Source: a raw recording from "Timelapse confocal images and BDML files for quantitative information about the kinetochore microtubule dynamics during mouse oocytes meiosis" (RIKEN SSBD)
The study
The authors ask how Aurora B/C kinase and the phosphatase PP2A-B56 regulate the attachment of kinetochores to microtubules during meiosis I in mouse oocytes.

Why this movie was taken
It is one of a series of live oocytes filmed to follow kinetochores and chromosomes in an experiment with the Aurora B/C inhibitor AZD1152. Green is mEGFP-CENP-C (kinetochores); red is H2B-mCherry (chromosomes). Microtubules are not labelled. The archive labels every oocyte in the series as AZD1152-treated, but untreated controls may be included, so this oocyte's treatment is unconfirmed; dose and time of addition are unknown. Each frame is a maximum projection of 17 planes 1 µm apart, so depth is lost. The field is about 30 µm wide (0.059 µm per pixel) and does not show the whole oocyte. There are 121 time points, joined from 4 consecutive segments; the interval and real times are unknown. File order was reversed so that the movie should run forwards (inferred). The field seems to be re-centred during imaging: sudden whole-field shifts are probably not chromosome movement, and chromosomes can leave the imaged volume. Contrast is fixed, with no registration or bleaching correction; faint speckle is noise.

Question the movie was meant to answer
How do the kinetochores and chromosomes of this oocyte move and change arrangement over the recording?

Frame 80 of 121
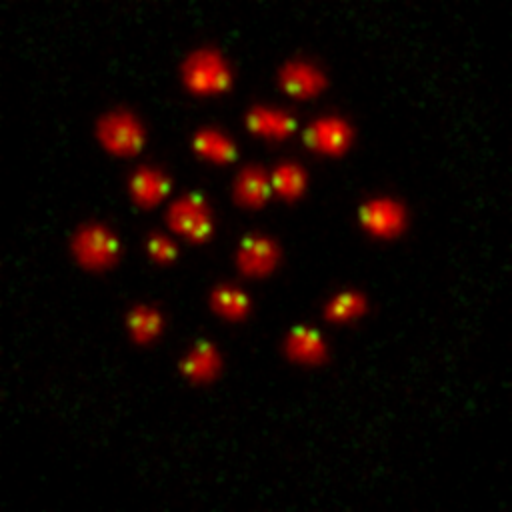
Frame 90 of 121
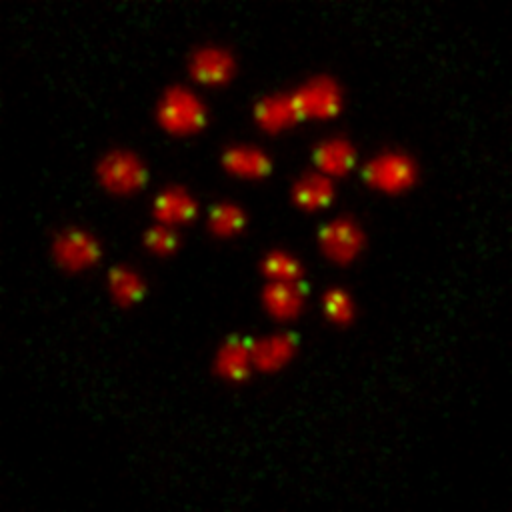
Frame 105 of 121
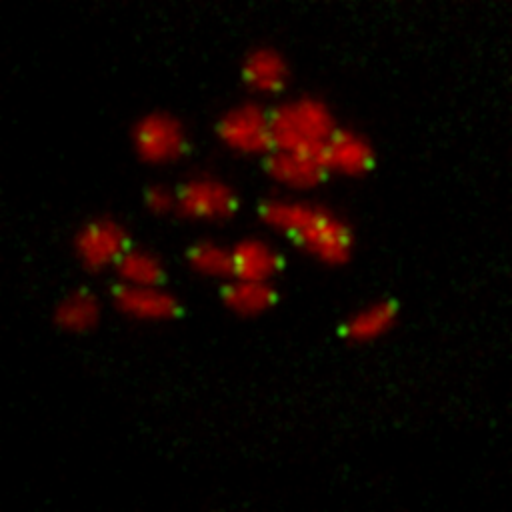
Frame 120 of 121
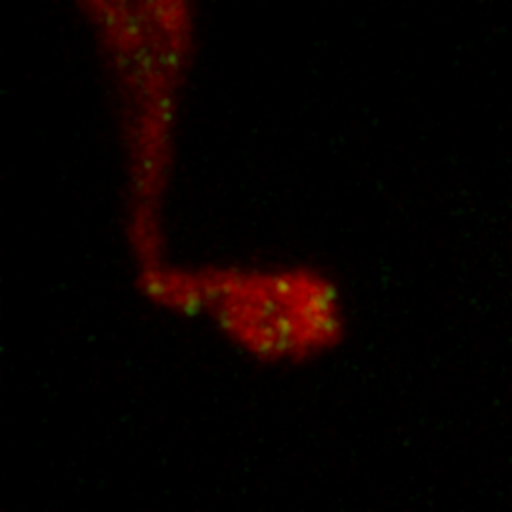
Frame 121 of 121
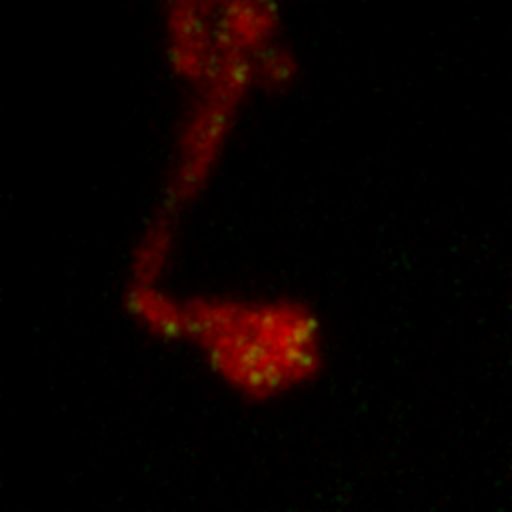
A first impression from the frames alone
General bipolar stretching precedes anaphase without any plate. Frames show mean CENP-C spacing rising to about 2.7 µm by 105, with chromatin elongating, while bivalents stay scattered over nearly 20 µm along the shared axis. Homologues begin separating by 111. The group remains broad throughout, which argues against tilt alone, because a belt swinging edge-on should have narrowed. Stretching and congression usually go together in metaphase I. I infer that tension and alignment are uncoupled here, and that anaphase was permitted despite unaligned bivalents. Reduced Aurora B/C activity could contribute through attachment correction, congression or checkpoint signalling, but this is unproven.

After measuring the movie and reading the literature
Chromosome pairs divide without a clear plate
In one mouse egg cell (and one of three others checked) the paired chromosomes mostly point the same way and their kinetochores look far apart before division, yet the pairs stay spread out instead of lining up in a narrow band; part of the apparent stretching is probably the spindle turning in a flattened image.

The decisive tests could not be run: the files are maximum projections without depth, microtubules are unlabelled, and no oocyte is a confirmed control. The projection itself could produce part of the finding.

In meiosis I the homologues of each bivalent should be pulled towards opposite poles and gather at the spindle equator before separating. The first reader saw pulling without gathering.

Much of the observation holds. Projected kinetochore spacing doubles, from a median of 1.02 um (frames 60-69) to 2.21 um (108-110), and pairs wider than 2 um rise from 2% to 58%: a majority, not all. Frame 105 gives 2.2-2.4 um, not 2.7. Axes are mostly parallel, and chromatin spans 17-19 um along them. Homologues part between frames 110 and 111.

Oocyte 120716_L5, which forms a visible plate, is the comparison. Its chromatin is 0.55-0.78 times as wide along the kinetochore axis as across it; here the ratio is 0.94-1.21 in 13 of 13 frames. A flat round plate at any tilt must look shortest along the kinetochore axis. The two axes differ by 1-12 degrees in L5 but by 43-54 degrees here in 9 of 9 frames. An ordinary tilted plate is therefore unlikely. Against this reading, the group does flatten (short-axis RMS 4.66 to 3.38 um), tracked positions in frames 100-104 compress as a tilting plate would (n=8), and brightness as a depth cue gives mixed signs. A skewed belt may have been forming when anaphase began.

'Stretching' is less secure. Lack of narrowing argues against a tilting plate but not against a broad cloud turning. Between frames 50 and 84 kinetochores lie over bright chromatin, as in rods seen nearly end-on; later they sit at the ends while width stays about 1.9-2.0 um, as turning predicts. Peripheral bivalents also lose part of their inward kinetochore offset, so some real gain is plausible.

The pattern appears in 2 of 4 oocytes. 120713_L12 repeats it and divides with chromatin bridges. 120716_L12 lacks a plate but hardly stretches and ends as a clump. Cause is untested.

The biology is largely expected. The nearest opened paper reports misalignment and homologue separation after AURKB/C disruption, likened to AZD1152, and anaphase despite some misaligned bivalents is reported. The probable source, Yoshida 2015, could not be opened; citing papers say it treats stretching and this inhibitor. What remains new is the geometry of a mostly unaligned set, which needs 3D data and confirmed treatment. I rate this a new case of a known kind.

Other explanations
1. Tilted ordinary flat plate, constant 3D spacing: predicts the extent along the kinetochore axis to fall to roughly 0.8 of the perpendicular; observed 1.03 and a misdirected short axis. For it: compression in 100-104 (n=8), overall flattening, and opposite depth-proxy signs in 100-104. About 15%; an elliptical, buckled or incompletely imaged plate is not excluded without z.
2. Turning of a broad, non-plate cloud whose bivalents were already stretched by about frame 55-60: explains rising spacing, constant width, and kinetochores moving from over the chromatin to its ends. About 35% as sole cause of the spacing rise; the reader's test does not exclude it.
3. True late stretching alone, fixed orientation: about 20%; explains less well the end-on look of frames 50-84.
4. Late congression still in progress when anaphase began: short axis shrinks up to frame 110; about 45%, compatible with the main explanation.
5. Tracking, drift, bleaching or splice artefact: under 5%; translation cancels and no join is seen in 90-110.
6. Drug effect versus natural variation: cannot be decided.

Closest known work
Nearest opened: PMC3937256 (passages; Balboula & Schindler 2014): selective AURKC disruption gives persistent misalignment at metaphase I; combined AURKB/C disruption gives misalignment, univalents (separated homologues) and failed cytokinesis, said to be identical to high-dose ZM447439 or AZD1152. Same: misalignment with homologue separation. Left as new here: only the geometry, i.e. kinetochore spacing and shared axes measured in unaligned bivalents before anaphase, in 2 of 4 oocytes of unknown treatment.
PMC4534787 (passages): review; Aurora-C kinase-dead oocytes show misalignment and premature segregation, partly reproduced by high-dose ZM/AZD.
PMC3898714 (passages): states meiosis I is unaffected by rare achiasmatic or misaligned bivalents; cites Lane 2012 (APC timing predicted by attachment, not bivalent alignment or tension), Gui & Homer 2012 and Kolano 2012. Same principle; there rare or few misaligned bivalents.
PMC3347686 (Gui & Homer): tried, not available; title only.
PMC5733479 (passages): review; leaky oocyte checkpoint.
PMC3816256 (passages): Sgol2 loss increases stretching and delays biorientation; AZD1152 removes MCAK from kinetochores.
PMC12457643 (passages): Kif11 loss leaves outer bivalents unstretched, anaphase delayed or blocked. Contrast.
PMC7363986 (passages): summarises Yoshida 2015.

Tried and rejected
Affine tracking of bivalent centres: chains kept only 6-13 bivalents, residuals about 0.5-1.1 um, mixed outcome (100-104 fits plate tilt, 102-108 does not). Depth from brightness: signs change between epochs, and no tilted-plate positive control succeeded with it; inconclusive. Isolated-blob shape: modest rise, biased to isolated bivalents. Automatic pairing is unreliable in crowded frames 109-113, so extents there use chromatin mass. Rejected: the reader's claim that lack of narrowing rules out tilt as source of the spacing rise (it only disfavours a tilting flat plate); 2.7 um at frame 105 (2.2-2.4); and 'all bivalents'.

